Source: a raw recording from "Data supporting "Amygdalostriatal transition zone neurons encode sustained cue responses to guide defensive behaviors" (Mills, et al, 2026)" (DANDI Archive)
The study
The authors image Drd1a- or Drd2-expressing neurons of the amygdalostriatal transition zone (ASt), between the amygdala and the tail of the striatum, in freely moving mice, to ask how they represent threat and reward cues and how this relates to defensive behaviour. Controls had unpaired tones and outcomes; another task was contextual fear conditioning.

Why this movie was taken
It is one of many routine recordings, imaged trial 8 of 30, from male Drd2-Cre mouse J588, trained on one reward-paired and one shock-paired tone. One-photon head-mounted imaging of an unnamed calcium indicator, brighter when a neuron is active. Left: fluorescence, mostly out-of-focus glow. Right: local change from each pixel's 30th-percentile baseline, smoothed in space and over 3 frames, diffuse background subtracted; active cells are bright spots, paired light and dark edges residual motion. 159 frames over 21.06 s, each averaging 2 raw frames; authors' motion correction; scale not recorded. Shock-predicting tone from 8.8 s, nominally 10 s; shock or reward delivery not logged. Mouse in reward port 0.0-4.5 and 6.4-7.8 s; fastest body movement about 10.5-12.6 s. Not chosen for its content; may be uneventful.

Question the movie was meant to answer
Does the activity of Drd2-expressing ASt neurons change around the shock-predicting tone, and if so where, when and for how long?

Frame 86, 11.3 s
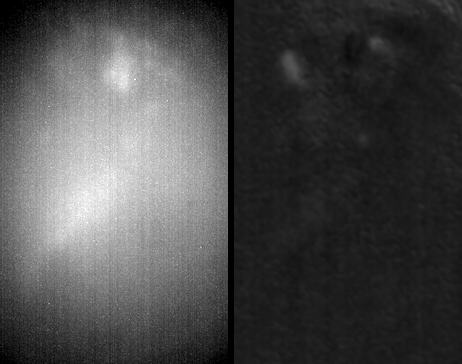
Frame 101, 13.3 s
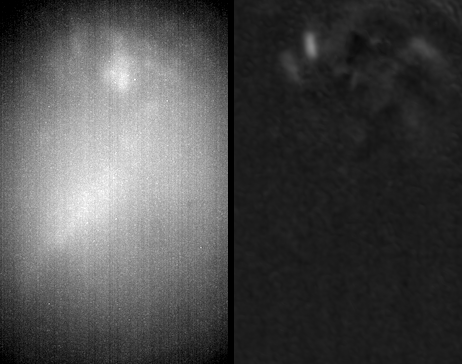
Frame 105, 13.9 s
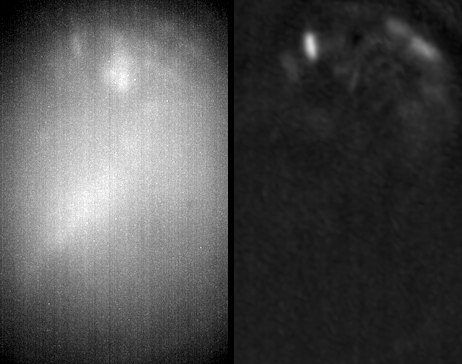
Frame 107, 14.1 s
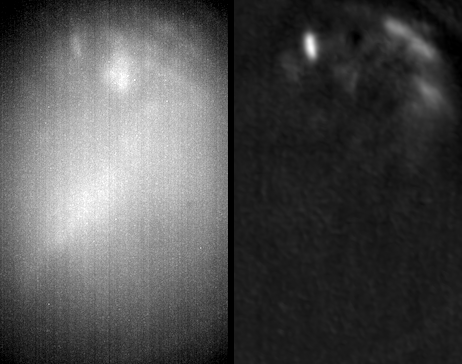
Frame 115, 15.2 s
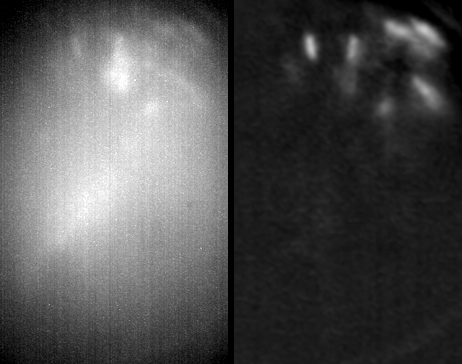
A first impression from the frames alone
Resolved Drd2 activity is poor during the fastest movement and surges once the mouse is almost still. Seen: from about 10.5 to 12.6 s no source clearly joins and existing signals drain. From 13.1 s the compact cell and the edge group rise strongly in calm tissue, with raw glow climbing around them. Background supplies the movement times. Established: indirect-pathway neurons in much of dorsal striatum are often more active during movement, so this order is the opposite of a simple movement signal. Inference: the cells may report immobility, movement termination or freezing, or threat processing that builds during the tone. One trial cannot separate these, and motion during running could hide weak cells.

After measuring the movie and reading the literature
Threat-tone spots brighten after running stops, once
In one trial of one mouse, no bright spots switched on while it ran during a shock-warning tone and five did within two and a half seconds after it stopped, but no other mouse clearly repeated this, so it may be only a late response to the tone or chance.

The order of events is real in this movie; its cause is untested, because other trials of J588 that could separate tone time from stop time were not available.

Of 18 separate onsets, 17 confirmed in the raw panel, none falls in the run at about 450-490 px/s (10.5-12.6 s) and five fall in the next 2.6 s. A compact spot and an edge spot leave baseline at 13.06 s, further edge spots at 13.6-14.0 s and a rod-shaped cell at 15.06 s, while earlier signals fade. A fixed landmark stays within 0.25 px until 13.9 s, and artificial rises of a fifth of the display range are found equally often in the run and in stillness, 90%. Strong onsets were therefore not hidden; weak ones could have been. Spots after about 15.5 s are less safe because residual shift grows to 2.5 px.

Several measurements speak against a stop signal. Ten of 18 onsets come before the run, most before the tone. The mouse was equally slow at 0-4.4 s and the compact and edge spots stayed dark, although the rod cell fired. Random shifts of the onsets give both the empty run and the cluster 3.1% of the time, in windows chosen after the fact. In the two other shock-tone mice it does not repeat: J650 has four onsets before its stop and none after, its brightest cell rising at tone onset; J642 shows no increase at two stops and is quiet while still. The unpaired mouse J634 has more onsets after two of five stops, which neither needs the threat nor makes a rule. 

I favour late, staggered responses during the tone (about 50%), inferred from the paper's report of heterogeneous Drd2 responses over 1-10 s of this tone. Against that, the delay here is four seconds, J650 responded at once, and spots were active before the tone. Chance ordering (about 25%) and a stop or immobility signal in a few cells (about 20%) remain open.

The source paper tested movement in ASt electrophysiology and found cue rather than motor coding; in the parts I read it does not align Drd2 calcium signals to stops in this task. Nearest outside it, indirect-pathway cells of the ventral tail striatum are more active in movement than freezing, while in dorsal striatum offset groups and relative activity in immobility are known. What is left as new is one order in one trial. Aligning all J588 shock trials separately to tone and to stops would decide.

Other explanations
1. Ongoing sparse activity, order by chance (about 25%). For: onsets throughout, 10 of 18 before the run; joint chance 3.1% for windows chosen afterwards. Against: the group at 13-15 s is the brightest in the clip.
2. Stop, freezing or immobility signal in some cells (about 20%). For: order here; J634 has more onsets after 2 of 5 stops; indirect-pathway cells are relatively active in immobility in dorsal striatum (PMC10435545). Against: J650 4 before and 0 after its stop; J642 no increase at 2 stops, quiet while still, brighter with movement (r=+0.60, part may be motion); stillness at 0-4.4 s did not recruit the group; the paper could not decode freezing or darting from ASt electrophysiology.
3. Suppression by running with rebound (about 4%). No dip below baseline was shown; the fading began before the run.
4. Motion, focus or processing artefact for the first strong rises (about 1%). 17 of 18 onsets appear in the raw panel. Spots after about 15.5 s are less safe, because residual shift reaches 2.5 px.

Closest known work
PMC13592531 (opened): nearest; same data and region, Drd2 responses during the tone; its movement test used electrophysiology, not Drd2-identified, and favoured cue coding.
PMC9897731 (opened): neighbouring ventral tail striatum, miniscope, indirect-pathway cells in auditory fear learning; more active in movement than freezing with or without the tone, opposite to this trial.
PMC10435545 (opened by keyword): dorsal striatum open field; average activity is lower in direct- than indirect-pathway cells in immobility, the reverse of many moving behaviours; no threat.
PMC12590872 (opened by keyword): dorsolateral striatum, head-fixed; indirect-pathway onset and offset groups; no threat.
PMC7884702 (abstract only): D2 cells of the tail striatum in sound-driven freezing and flight.
Left as new: only the order in one trial of one ASt mouse.

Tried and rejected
Focus or shift for the first rises; running hiding strong rises; panel scaling or background subtraction (17 of 18 onsets have a local raw rise). The clip baseline is a fixed image per pixel and two-frame averaging plus 3-frame smoothing blurs onset by a few tenths of a second; neither makes a several-second order, but the 21 s excerpt was one of 30 trials and the pattern was picked by eye. The whole-field shift estimate was biased by newly lit cells, so a landmark was used; its first run crashed, redone in a check. Population versus log speed here: r=-0.23, uninformative. Detections in J919 (250) and J642 (258 merged, 30 confirmed) are mostly noise at those display gains and are not cell counts.

